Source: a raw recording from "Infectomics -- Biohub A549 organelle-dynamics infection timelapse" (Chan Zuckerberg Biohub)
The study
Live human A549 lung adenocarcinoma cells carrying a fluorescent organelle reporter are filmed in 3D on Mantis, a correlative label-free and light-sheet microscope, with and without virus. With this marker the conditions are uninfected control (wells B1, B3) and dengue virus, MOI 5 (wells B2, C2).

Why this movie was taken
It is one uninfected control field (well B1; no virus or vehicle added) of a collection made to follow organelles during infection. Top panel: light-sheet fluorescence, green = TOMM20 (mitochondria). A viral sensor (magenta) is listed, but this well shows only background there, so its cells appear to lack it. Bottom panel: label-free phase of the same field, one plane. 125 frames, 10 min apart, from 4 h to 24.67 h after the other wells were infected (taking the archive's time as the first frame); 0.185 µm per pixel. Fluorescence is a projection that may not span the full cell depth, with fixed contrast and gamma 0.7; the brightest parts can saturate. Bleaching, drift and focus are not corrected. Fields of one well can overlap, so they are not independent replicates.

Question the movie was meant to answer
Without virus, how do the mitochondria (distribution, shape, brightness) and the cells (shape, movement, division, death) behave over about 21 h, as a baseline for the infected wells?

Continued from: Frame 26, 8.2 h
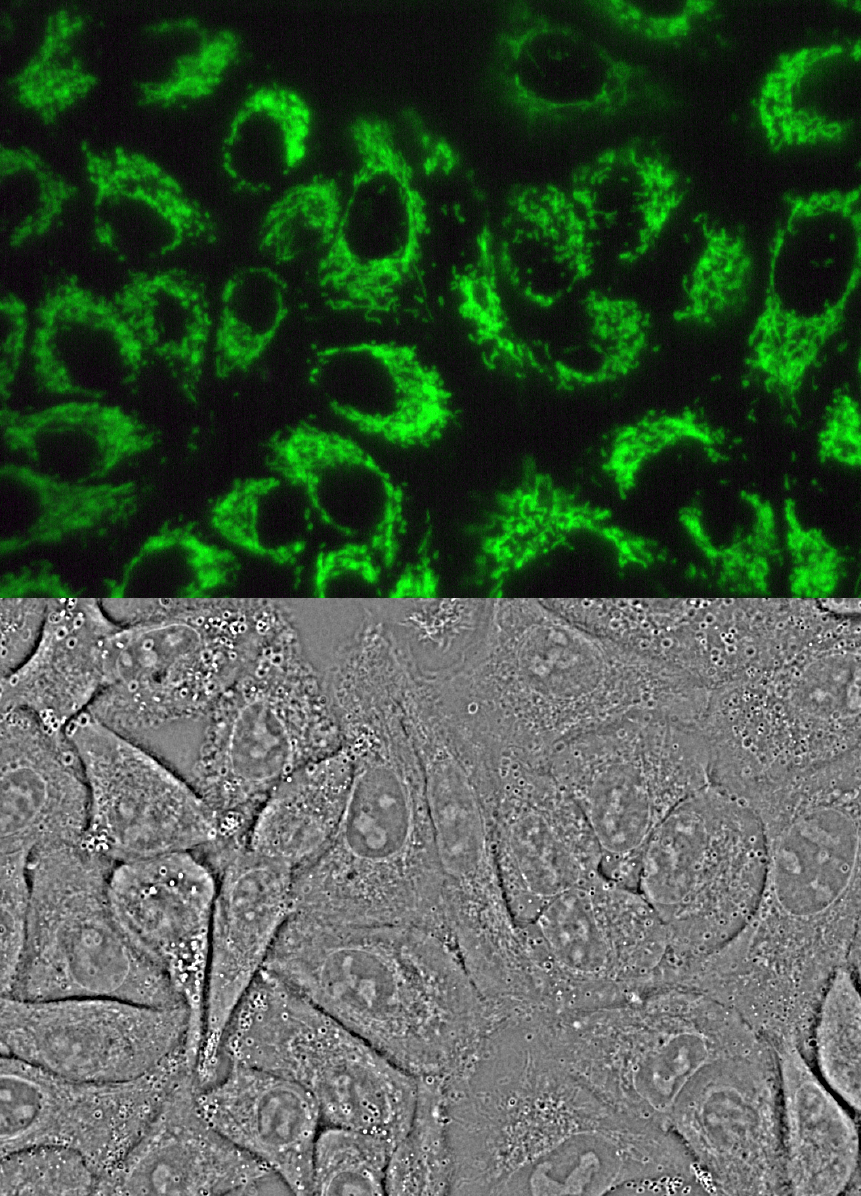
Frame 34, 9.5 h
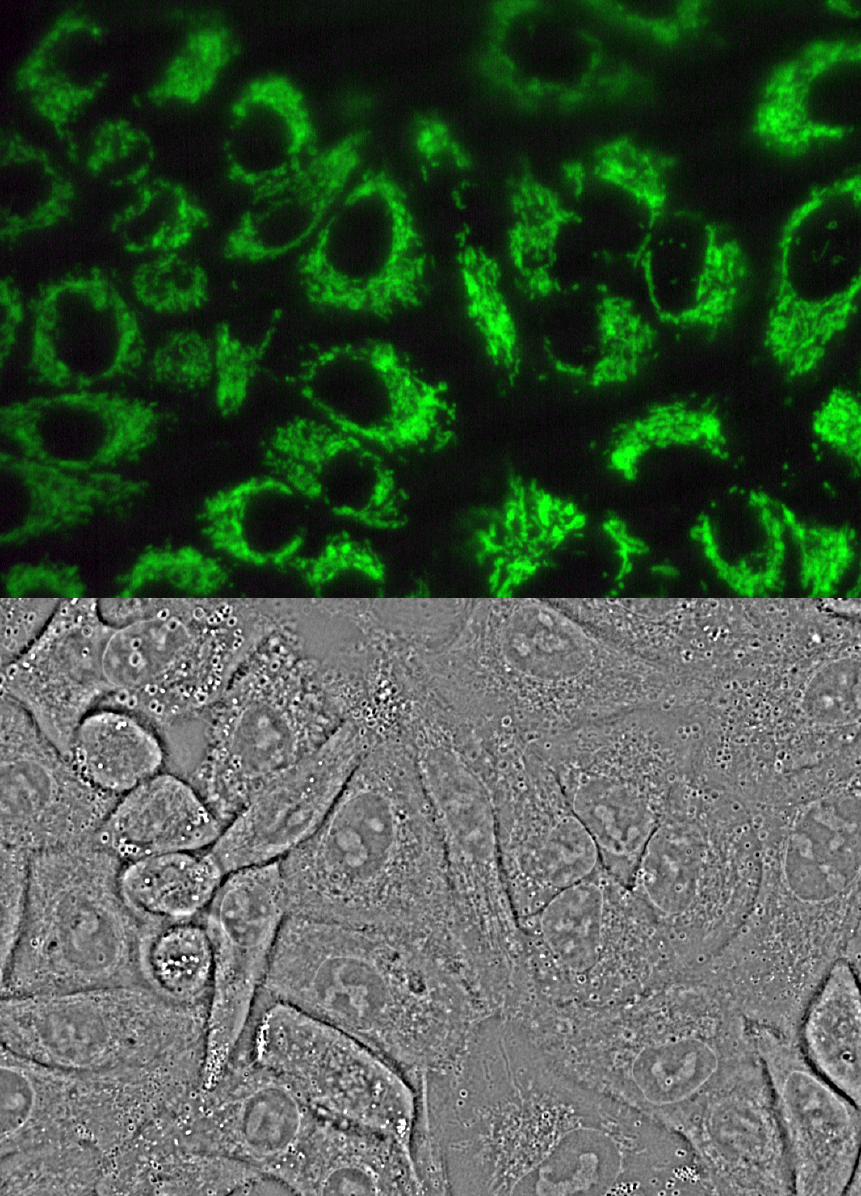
Two adjacent cells on the left have divided in quick succession, the fourth and fifth divisions. The kite-shaped cell was still angular at 8.8 h, an oval with scattered mitochondrial pieces at 9.0 h, and two bodies by 9.3 h. Its droplet-rich neighbour rounded by 9.2 h and became two by 9.5 h, so the four-cell chain is two sister pairs. The closeness could be chance or shared cell-cycle timing.

In the second pair, droplets had gathered in the mother's tail before rounding, and the lower daughter now looks especially rich in them, so this cargo was probably shared unevenly. Both daughters contain mitochondria, whose dimness may again reflect cell height. One daughter of the kite-shaped cell is already angular, with mitochondria arcing around a dark centre.

Below them, another cell has become raised and angular, its mitochondrial ring shrinking and its nucleoli indistinct: possibly early mitosis, though contraction alone remains possible. The third pair's once-compact sister has elongated, its mitochondria fanning into the extension, while the narrow sister's lie bundled on the tail side of its nucleus.

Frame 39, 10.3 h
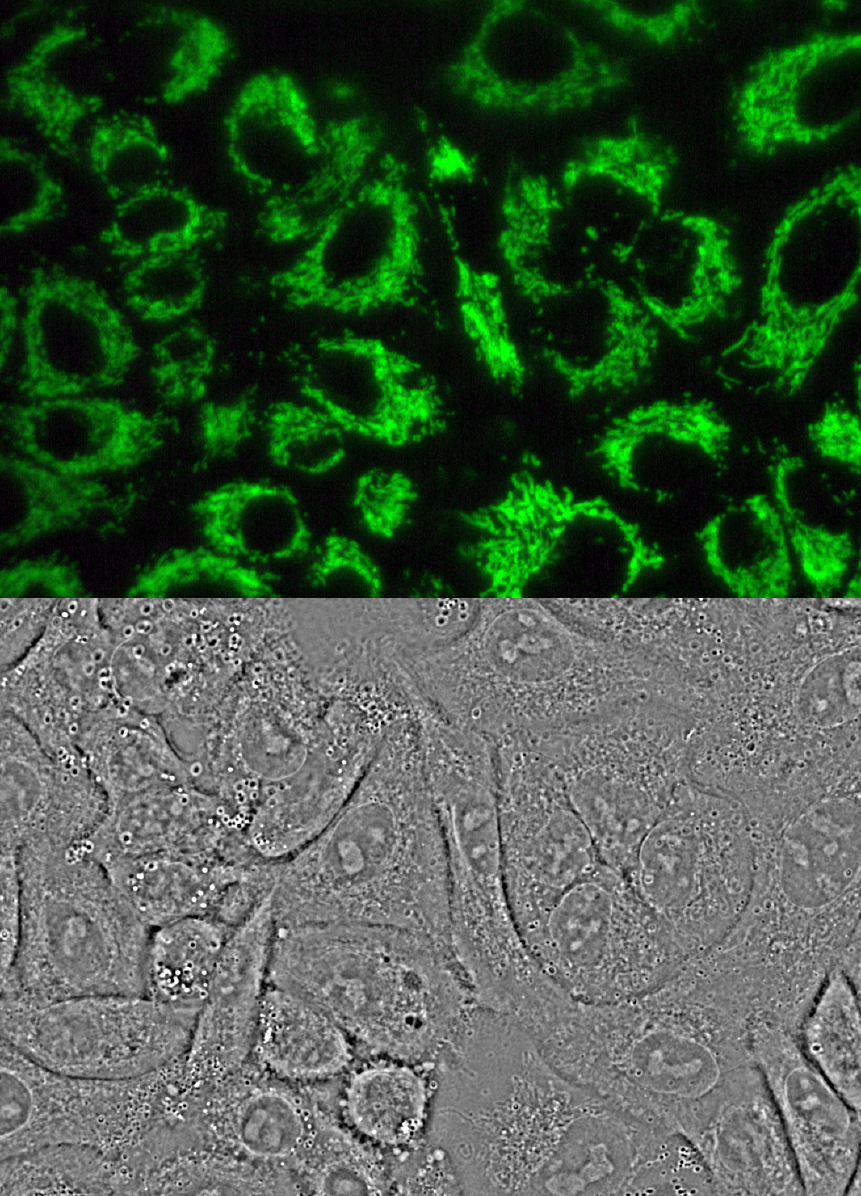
The raised cell below the two recent sister pairs has completed a sixth division, confirming that its contraction at 9.5 h was early mitosis. It rounded to an oval by 9.7 h, its mitochondrial ring breaking into short pieces around a dark centre, and became two bodies by 10.0 h. Both daughters received mitochondria. The upper one is flattening and already arcs its network around its probable nucleus, while its sister remains round and fringed, probably by blebs and retraction fibres, with mitochondria packed into a tuft. Sisters therefore re-spread at different rates.

The fourth and fifth pairs are mostly flat again, with mitochondria encircling dark nuclear areas; only the droplet-rich lower daughter stays compact.

Non-dividing cells also rearrange: at the gap, a mitochondrial strand now arches over the nucleus to join two formerly separate patches, perhaps by transport along microtubules. In the four-cell cluster, mitochondria concentrate on the outer sides of nuclei that sit close together, leaving only scattered fragments between them.

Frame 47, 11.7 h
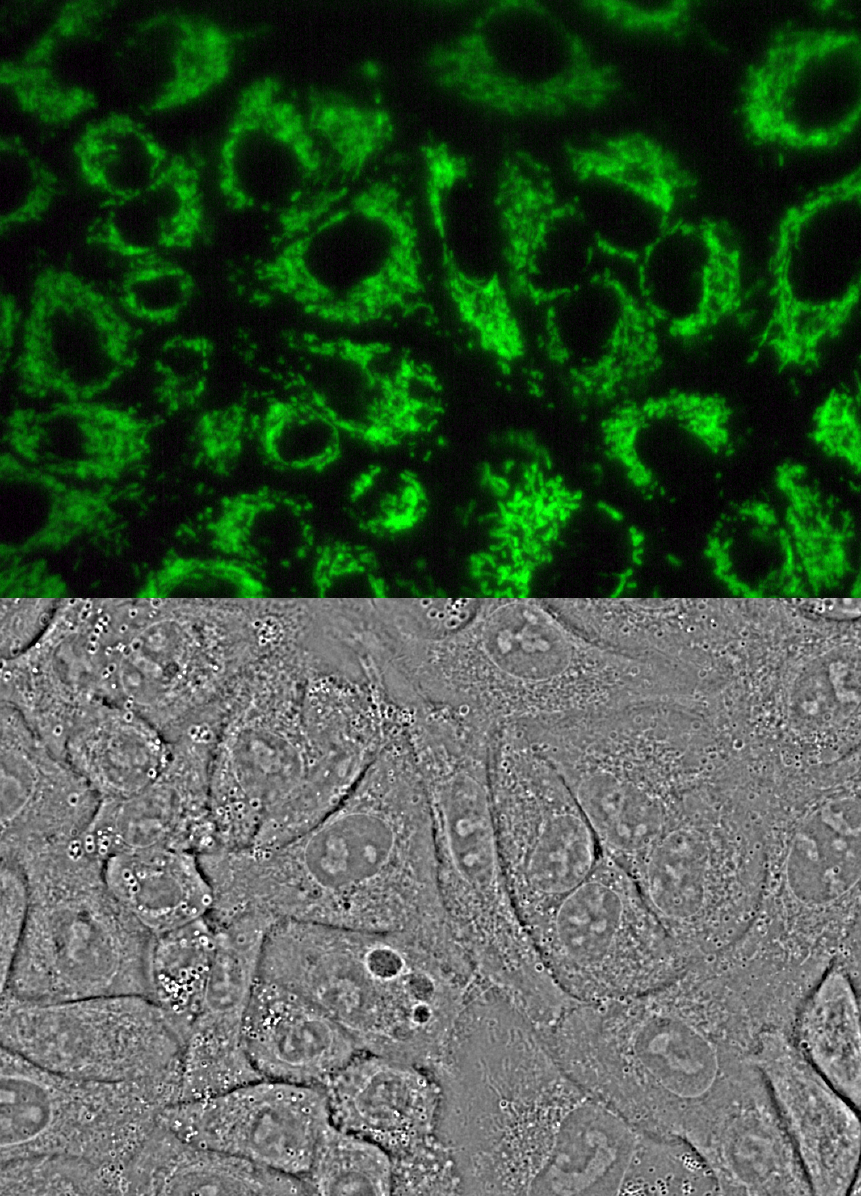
The inclusion-bearing cell is enlarging a set of vacuoles. Its two small dark inclusions begin to look ring-bound around 11.0 h, and by 11.5 h they have become sharply bounded vacuoles, the largest several times its former size. Mitochondria part around this region, leaving holes in a network that was continuous, so the vacuoles probably displace them. Swelling or fusion of late endosomes, lysosomes or phagosomes holding engulfed material could explain this. The nucleus remains intact and the cell stays flat, so nothing suggests death, and with no virus present such vacuoles belong to the baseline.

The sixth division's slower sister has finished spreading: its fringe was lost after 10.8 h, it is now angular, and its mitochondrial tuft has opened into a crescent with peripheral pieces. In the narrow cell beside the four-cell cluster, a mitochondrial strand alongside the nucleus now links patches at both ends. At the gap, the arch reported at 10.3 h has broken up, so such links are reversible. No new division is evident.

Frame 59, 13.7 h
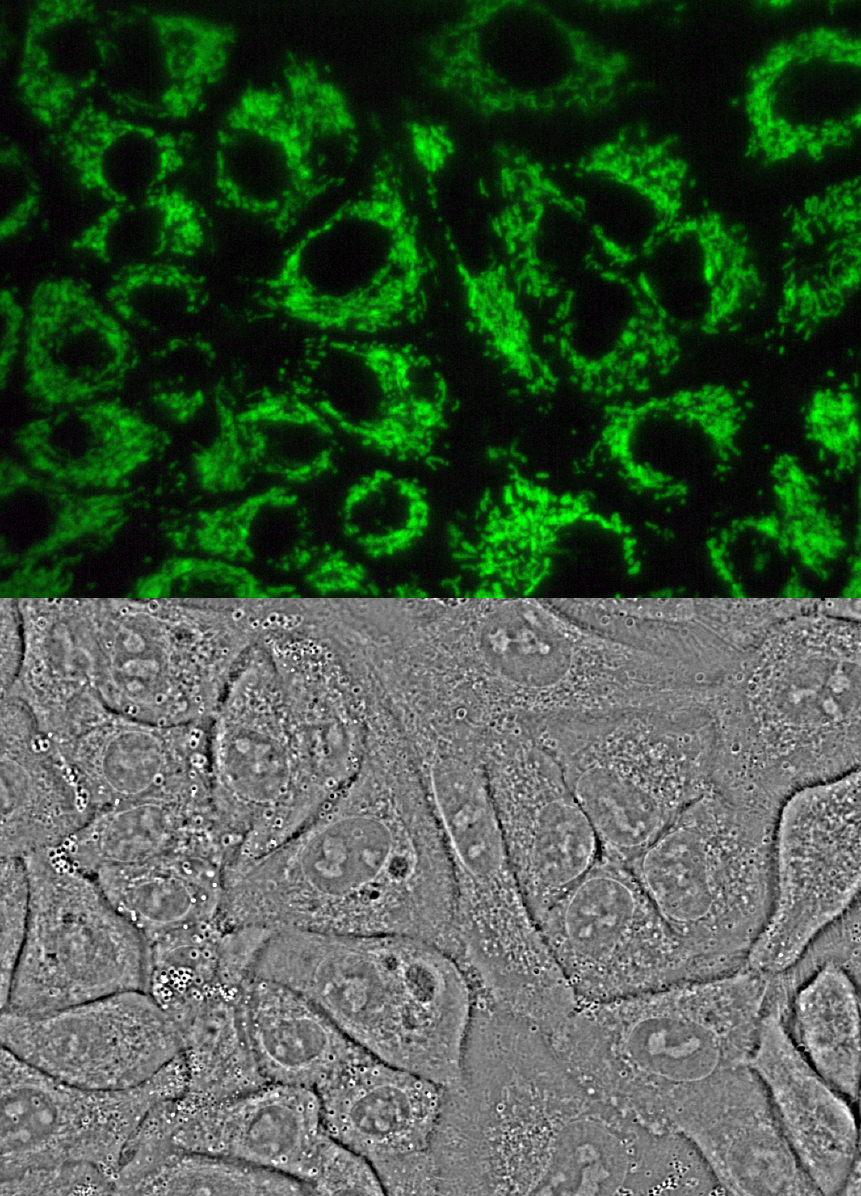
A seventh cell, the large one at the right whose mitochondria long ringed its nucleus, is probably entering mitosis. It was still flat, with its ring intact, at 13.3 h. By 13.7 h its margins have pulled in to a raised, angular outline, its nucleoli are gone, and short mitochondrial pieces fill the former nuclear space, suggesting that the nuclear envelope has broken down or that mitochondria now lie above and below the nucleus. Chromosomes are not visible, so division awaits confirmation.

The inclusion-bearing cell's vacuoles reverse. The largest was a sphere about 7 µm across at 12.0–12.5 h, lost its round outline by 12.7 h and was reduced to small dark bodies by 13.0 h as mitochondria filled its place; irregular vacuoles are enlarging again by 13.7 h. Fluid release followed by renewed swelling or fusion of endolysosomes could explain this. The cell above it regains dark inclusions beside an intact nucleus from about 12.0 h, having lost those it held at the start.

At the gap, a mitochondrial arch has re-formed over the nucleus, supporting reversible linking. The sixth division's slower sister now rings its nucleus with mitochondria.

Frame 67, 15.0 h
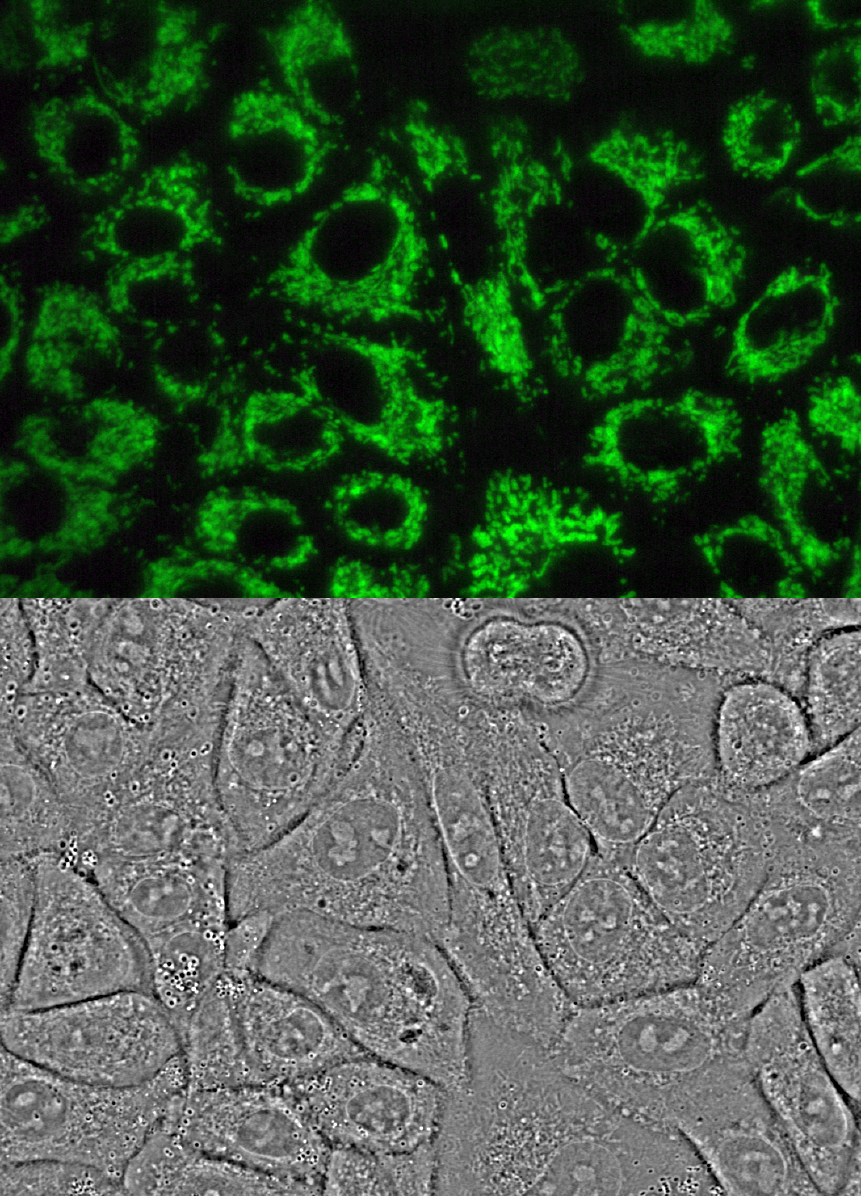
The sheet is passing through a run of divisions, and the ninth has been caught in cytokinesis. The large cell at the top was still flat at 14.5 h, a sphere fringed with retraction fibres by 14.8 h, and is now pinched at its middle. This is the first furrow seen directly; contraction of an equatorial actomyosin ring would be the usual driver. Its dim, short mitochondria occupy both halves, consistent with dispersed sharing.

The seventh division is confirmed: the raised cell at the right became two bodies by 14.2 h, and its lower daughter had flattened inside a full mitochondrial ring by 14.8 h, with nucleoli now visible. The ring-bearing cell above it rounded by 14.3 h and was two bodies by 14.7 h, the eighth division. A cell cut by the top edge also rounded on retraction fibres at 13.8–14.0 h and re-spread from 14.2 h, probably another mitosis, mostly out of view.

Below the four-cell cluster, an interphase cell closed its mitochondrial C into a ring by 14.5 h, so rings also form without division. The inclusion-bearing cell's vacuoles faded around 14.5 h and are prominent again, suggesting repeated swelling and shrinkage, though focal plane may contribute.

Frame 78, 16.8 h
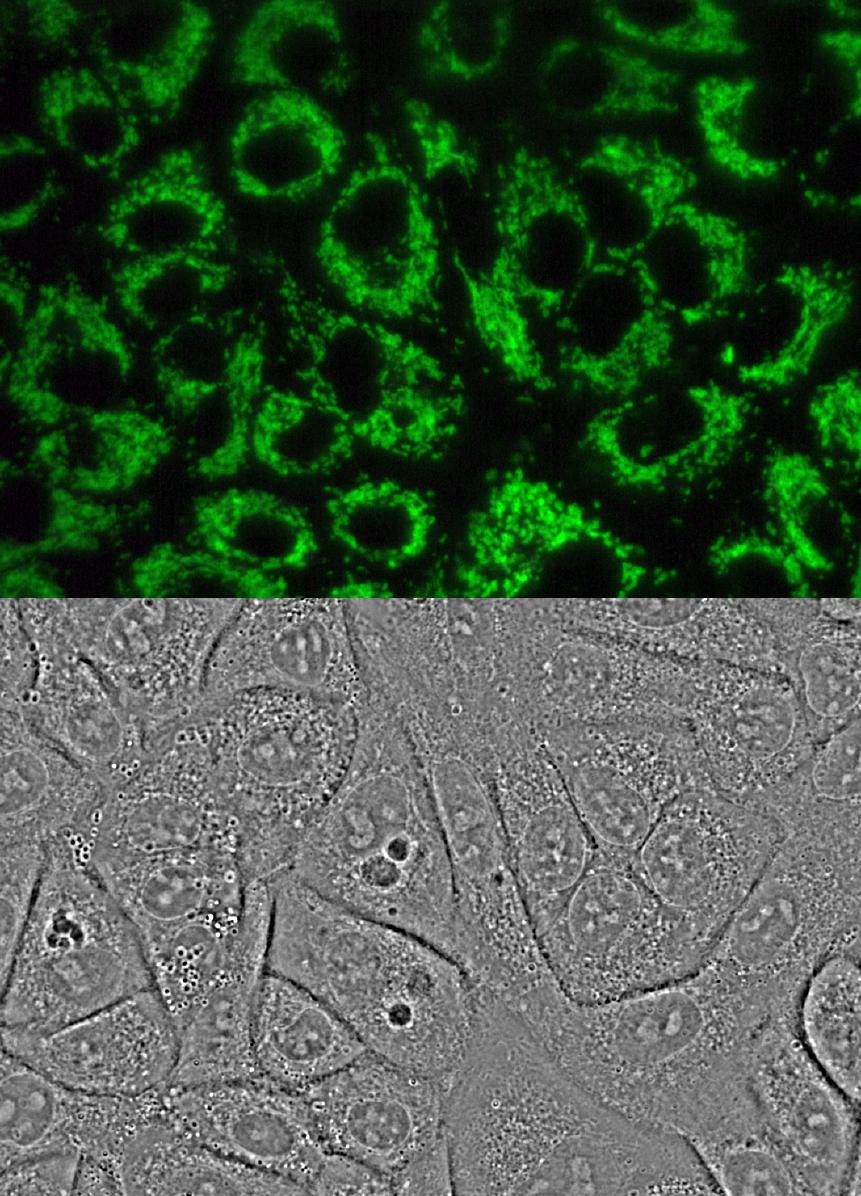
Vacuole swelling has become a feature of several cells. In the inclusion-bearing cell, mitochondria part around vacuoles at 15.3 h, fill back in by 16.0 h as these shrink, and by 16.8 h ring a new dark vacuole. This matching between channels supports real swelling and shrinkage displacing the network, rather than focus alone. The cell above it and the triangular cell at the left also enlarge vacuoles beside intact nuclei, probably endolysosomal. Whether this reflects normal turnover, crowding or imaging stress is unclear, but virus is not needed.

The ninth division is complete: its daughters were already flat by 15.3 h, and now one rings its nucleus with mitochondria while the dimmer sister gathers them on its far side. The visible eighth-division daughter has flattened too, its mitochondria becoming a crescent.

Rings also open without division: in the elongated cell at the right, mitochondria shift into a filamentous bundle along one side of the nucleus after 15.7 h. No new mitosis is evident within the field, although a cell cut by the lower-left edge stands raised at 15.8 h and lies flat by 16.0 h, so an event just outside cannot be excluded.

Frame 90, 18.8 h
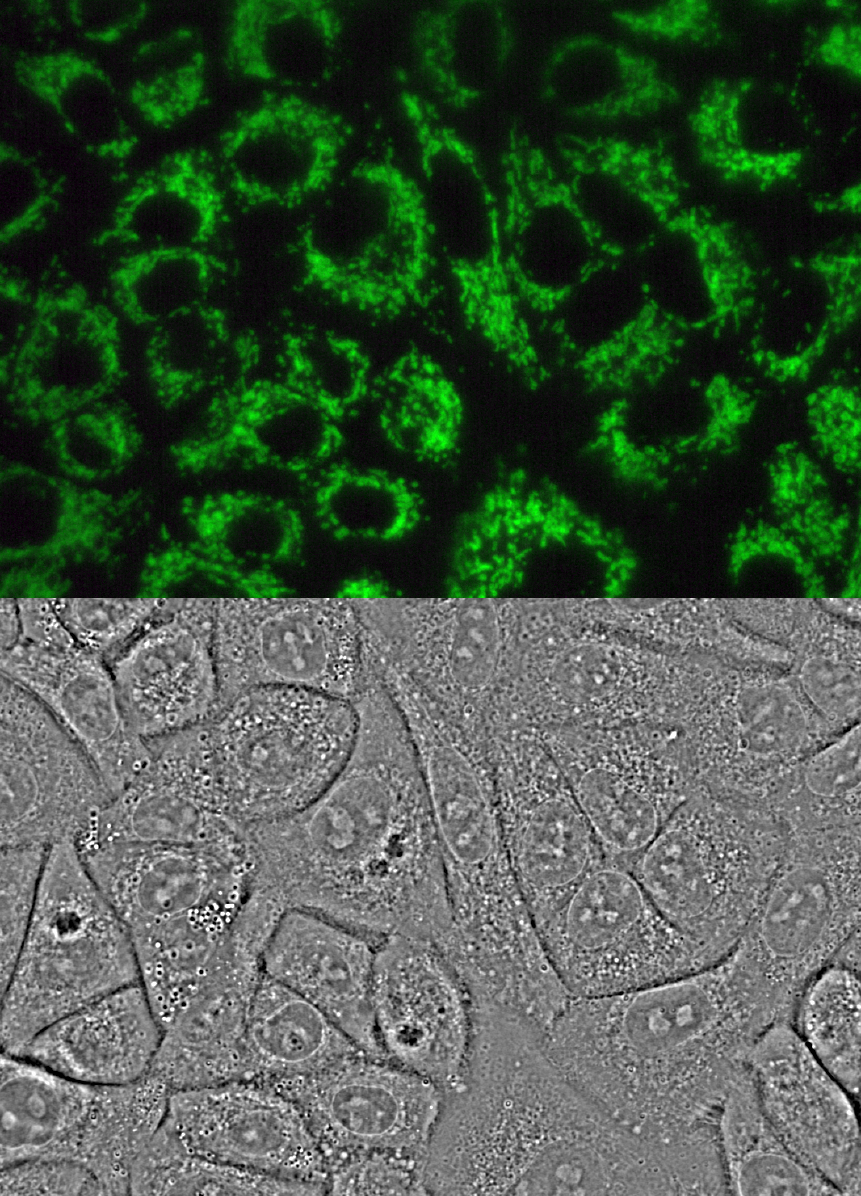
The inclusion-bearing cell has divided, so its repeated vacuole swelling did not block mitosis. It rounded by 17.2 h with its mitochondria scattered as short pieces, and became two bodies by 17.5 h. The right-hand daughter visibly inherited the dark vacuole and its mitochondria rebuild into a dense mass, while its sister forms a looser ring and regains nucleoli. Such large, few organelles are probably partitioned by chance, unlike the many small mitochondria that reach both daughters.

Two more divisions overlap this one: a cell at the upper left rounded by 17.8 h and was a blebbed pair by 18.2 h, and the cell below the triangular one rounded by 17.8 h and probably split soon after, leaving a smaller, re-flattened daughter.

In the vacuolated cell above, one large vacuole at 17.5 h gave way to a cluster of small ones, suggesting shrinkage or fission, and mitochondria refilled the hole by 18.8 h. The narrow cell again links its mitochondrial patches alongside its nucleus.

